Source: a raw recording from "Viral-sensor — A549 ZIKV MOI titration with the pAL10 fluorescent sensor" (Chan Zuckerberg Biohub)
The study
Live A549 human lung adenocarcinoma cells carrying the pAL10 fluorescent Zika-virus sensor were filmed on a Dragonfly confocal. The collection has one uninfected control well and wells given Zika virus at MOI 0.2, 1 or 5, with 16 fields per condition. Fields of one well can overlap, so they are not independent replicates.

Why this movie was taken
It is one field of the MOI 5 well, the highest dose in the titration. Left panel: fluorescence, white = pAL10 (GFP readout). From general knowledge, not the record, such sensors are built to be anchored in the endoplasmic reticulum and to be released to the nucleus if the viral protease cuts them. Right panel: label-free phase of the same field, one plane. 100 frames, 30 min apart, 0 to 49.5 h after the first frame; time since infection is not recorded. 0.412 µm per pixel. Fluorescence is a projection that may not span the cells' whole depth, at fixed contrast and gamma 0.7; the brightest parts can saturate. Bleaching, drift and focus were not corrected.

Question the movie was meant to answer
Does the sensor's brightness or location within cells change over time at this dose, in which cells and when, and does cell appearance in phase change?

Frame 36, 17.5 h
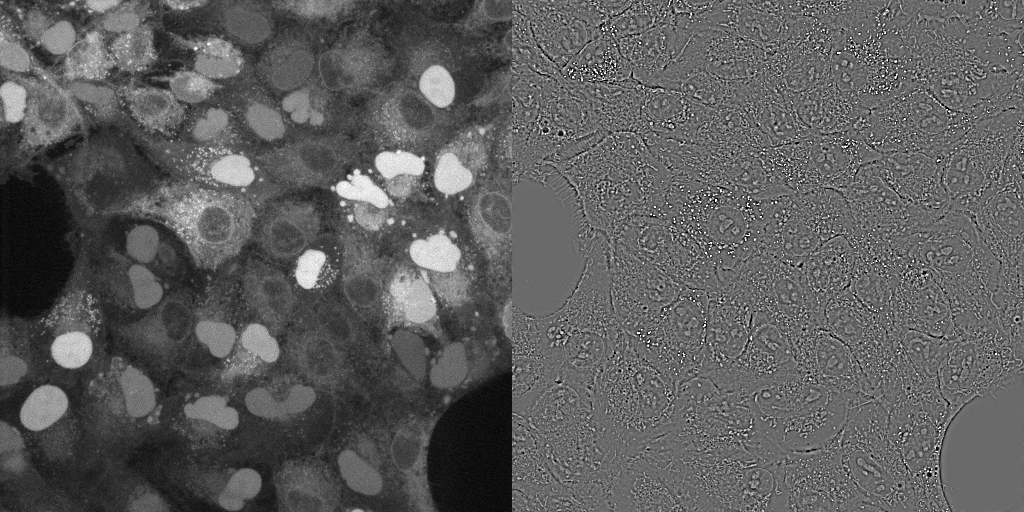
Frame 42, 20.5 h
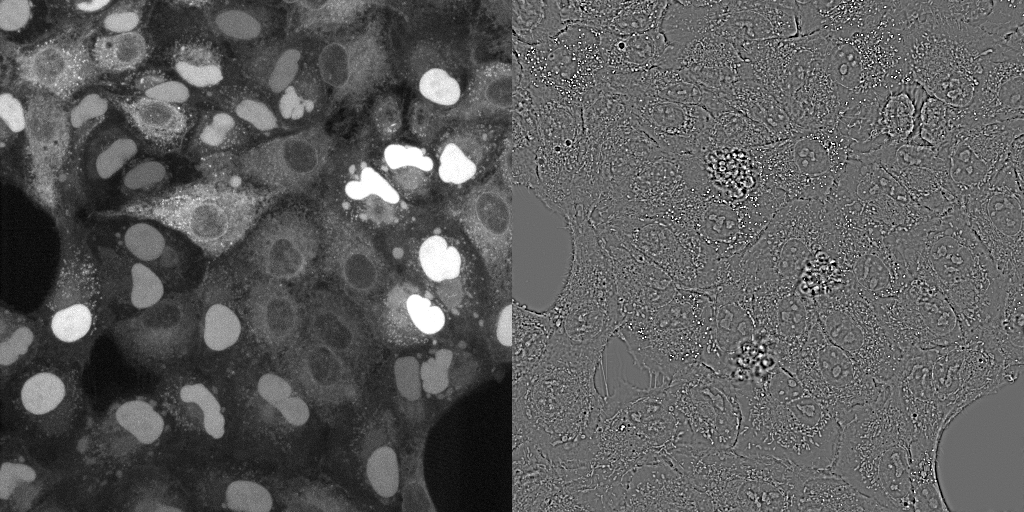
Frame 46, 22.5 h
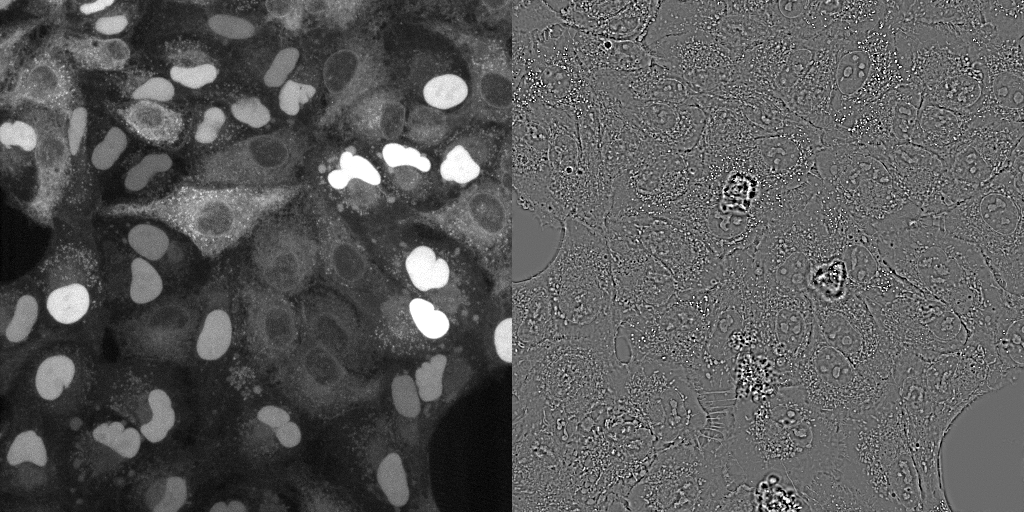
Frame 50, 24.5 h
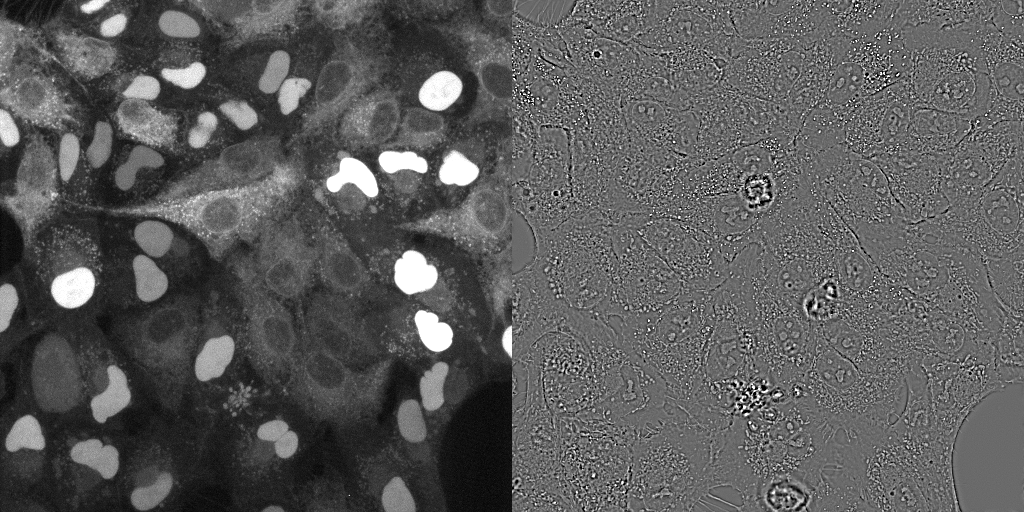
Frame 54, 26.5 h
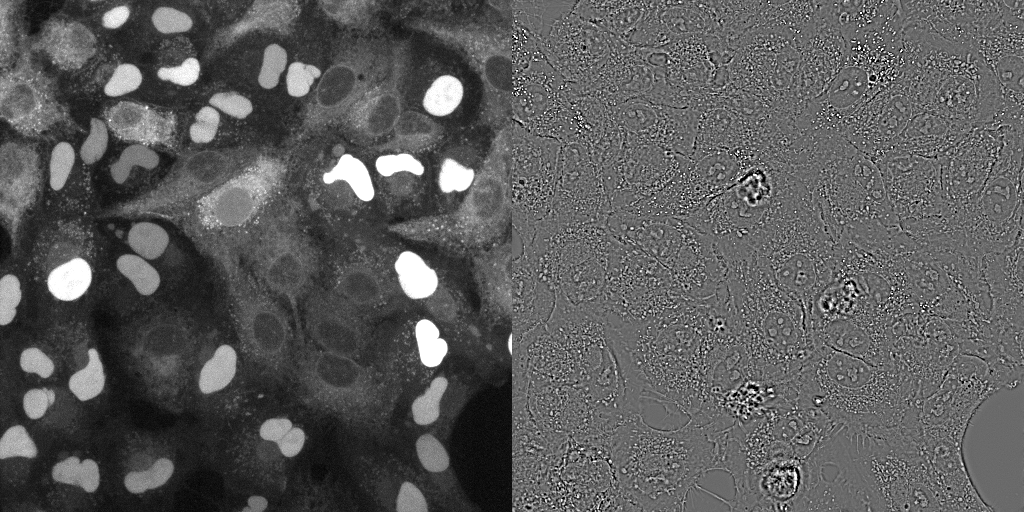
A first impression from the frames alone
Two converted phenotypes with very different survival: smooth nucleus with scattered puncta versus indented nucleus with a perinuclear zone. The first cells to die have smooth oval filled nuclei and many scattered cytoplasmic puncta at 16.5–19.5 h, and collapse by 20–20.5 h. The mid-right cells with equal or brighter nuclear reporter, a dim rounded perinuclear zone and bent nuclei survive a day or more longer, several to the end. A condensed perinuclear compartment may therefore mark a more tolerated infection state and dispersed puncta a pre-death state. The granular cell tempers this: it is punctate and round-nucleated after 28 h, yet lives another 19 h and divides.

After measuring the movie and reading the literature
Dotted infected cells do not reliably die sooner
In one field of Zika-infected lung cells, three of four dotted cells died early while nine of ten bent-nucleus cells did not, but three other fields of the same well did not repeat the difference clearly, and cells without marked dots died just as early.

When the viral protease cuts this sensor, GFP fills the nucleus. The first reader saw two kinds of converted cell in a high-dose field: oval nuclei with cytoplasmic dots that died at about 20 h, and bent nuclei beside a dim perinuclear zone that lived a day longer. Does appearance predict fate?

The decisive tests went against a strong claim, or cannot be run. In three other fields of the same well the difference did not clearly repeat (early deaths 4/11 dotted, 2/9 zone; p=0.64; aligned to each cell's conversion p=0.71). Power is low. There is no replication or death marker, so cause is untested.

What is seen: three dotted cells collapse at frames 41-42 in fluorescence and phase, while five zone cells at mid-right live to about frame 91 or the end. In that field, scored at frame 38, 3/4 dotted and 1/10 zone cells died by frame 60. The fourth dotted cell, with a similar dot count, divides at frames 68-71 and a product lives to frame 98; it had also acquired a zone by frame 65, so it is not a clean exception. Appearances interconvert in both directions.

Dots add nothing as a warning sign. Smooth cells without marked dots died early as often (5/10 against 7/15; aligned p=0.98), and measured dot number, nuclear solidity, area and brightness did not separate 15 early deaths from 29 later survivors. In the three cells dots are visible 5-6 h before death, but they look the same in the survivor.

The zone is less settled. Pooled across four fields, zone cells do outlive dotted cells (3/19 against 7/15 early deaths; p=0.046, aligned 0.044, uncertain cells dropped 0.038), and conversion time does not explain it. The lean is driven by the discovery field, classes were hand-set and not blind, and tests were not corrected for number. In one field both zone cells died before most dotted cells were lost.

Projection, gamma and saturation could blur dots or notches, so classes are softer than fates; deaths, seen in both channels, are not display artefacts.

The biology is in print: asymmetric aggresome-like clusters delay death pathways in Zika-infected A549 (PMC13288479); perinuclear ER compartments are known (PMC10754076; PMC13517270); and a similar sensor in A549 showed widely varying times from nuclear entry to death (PMC5850402). The record is silent.

I conclude that the anecdote is accurate but selected, dots are not a reliable pre-death sign in these 45 cells, and a moderate zone effect remains possible, not shown. Blind, conversion-aligned scoring across wells with dsRNA/NS3 and caspase markers would settle it.

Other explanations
1. A compact perinuclear replication compartment delays death (about 25-30% as a moderate effect). For: pooled p about 0.04; PMC13288479 reports that aggresome-like clusters in ZIKV-infected A549 delay death pathways. Against: other fields p=0.53-0.71; solidity no effect; zone identity untested; in field 003002 both zone cells die at about frame 67, before 4 of 5 punctate cells die or are lost to follow-up.
2. Puncta mark imminent death (about 5%). Against: same early mortality as smooth cells; in the three cells puncta are visible from about frame 29, 5-6 h before death, and the survivor P20 looks the same. The ring spot count is already 14-18 at frame 20 in those cells, so it also picks up ER granules and cannot date onset.
3. Puncta are residual ER sensor during conversion, with no fate meaning (compatible with the main explanation; untested).
4. Artefact. Death is in both channels, so not an artefact. A projection that misses part of the depth could hide or merge puncta, gamma and saturation could mask a zone or notch, and frame-38 scoring excerpts one moment; class membership is therefore softer than fate.

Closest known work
Nearest, PMC13288479 (opened): in A549 and neural progenitors ZIKV/WNV replication vesicles cluster asymmetrically at the MTOC as an aggresome; HDAC6 knockdown prevents this and raises CHOP; authors conclude that clustering delays death pathways. Same: virus, cell line, proposed idea. Differs: fixed-cell CHOP rather than live single-cell fate; no sensor puncta in the passages read. Left as new would be only a live fate-by-shape association, which is not established here.
PMC5850402 (opened): NLS-GFP ZIKV protease reporter in live A549; over 50% die within 16 h of nuclear translocation, about 80% by 40 h. Same: sensor principle, cell line, variable time to death. Differs: no phenotype-by-fate comparison in the passages read.
PMC10754076 (opened): ZIKV concentrates ER in perinuclear main replication compartments. Survival not in the passages read.
PMC13517270 (opened): juxtanuclear ZIKV compartment; NS3 builds a similar one and represses CHOP; SNB-19 cells.
PMC8435300, PMC11891074, PMC10766649: search results only.

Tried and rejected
Whole-movie automatic tracking swapped neighbours and ended tracks without death, so ends were checked by eye. Template tracks jump after death or division; recognised jumps were censored or not used; two divisions were rechecked in fixed wide crops. P7 and P9 in 003002 merge; one dies at about frame 45, either assignment gives the same class count. Classes were set by one observer who had seen montages, so not blind. Eight uncertain cells were dropped in a sensitivity test without changing the pooled result (p=0.038). Back-tracking gave no real conversion frame for S24, Z6, Z17 and S40 (set to frame 1) and is rough for cells with crowded neighbours. Several tests were run without multiplicity correction. My earlier statement that puncta precede death by 8-10 h was too long; the strips show 5-6 h securely. Field overlap by phase correlation was inconclusive because of shared banding.

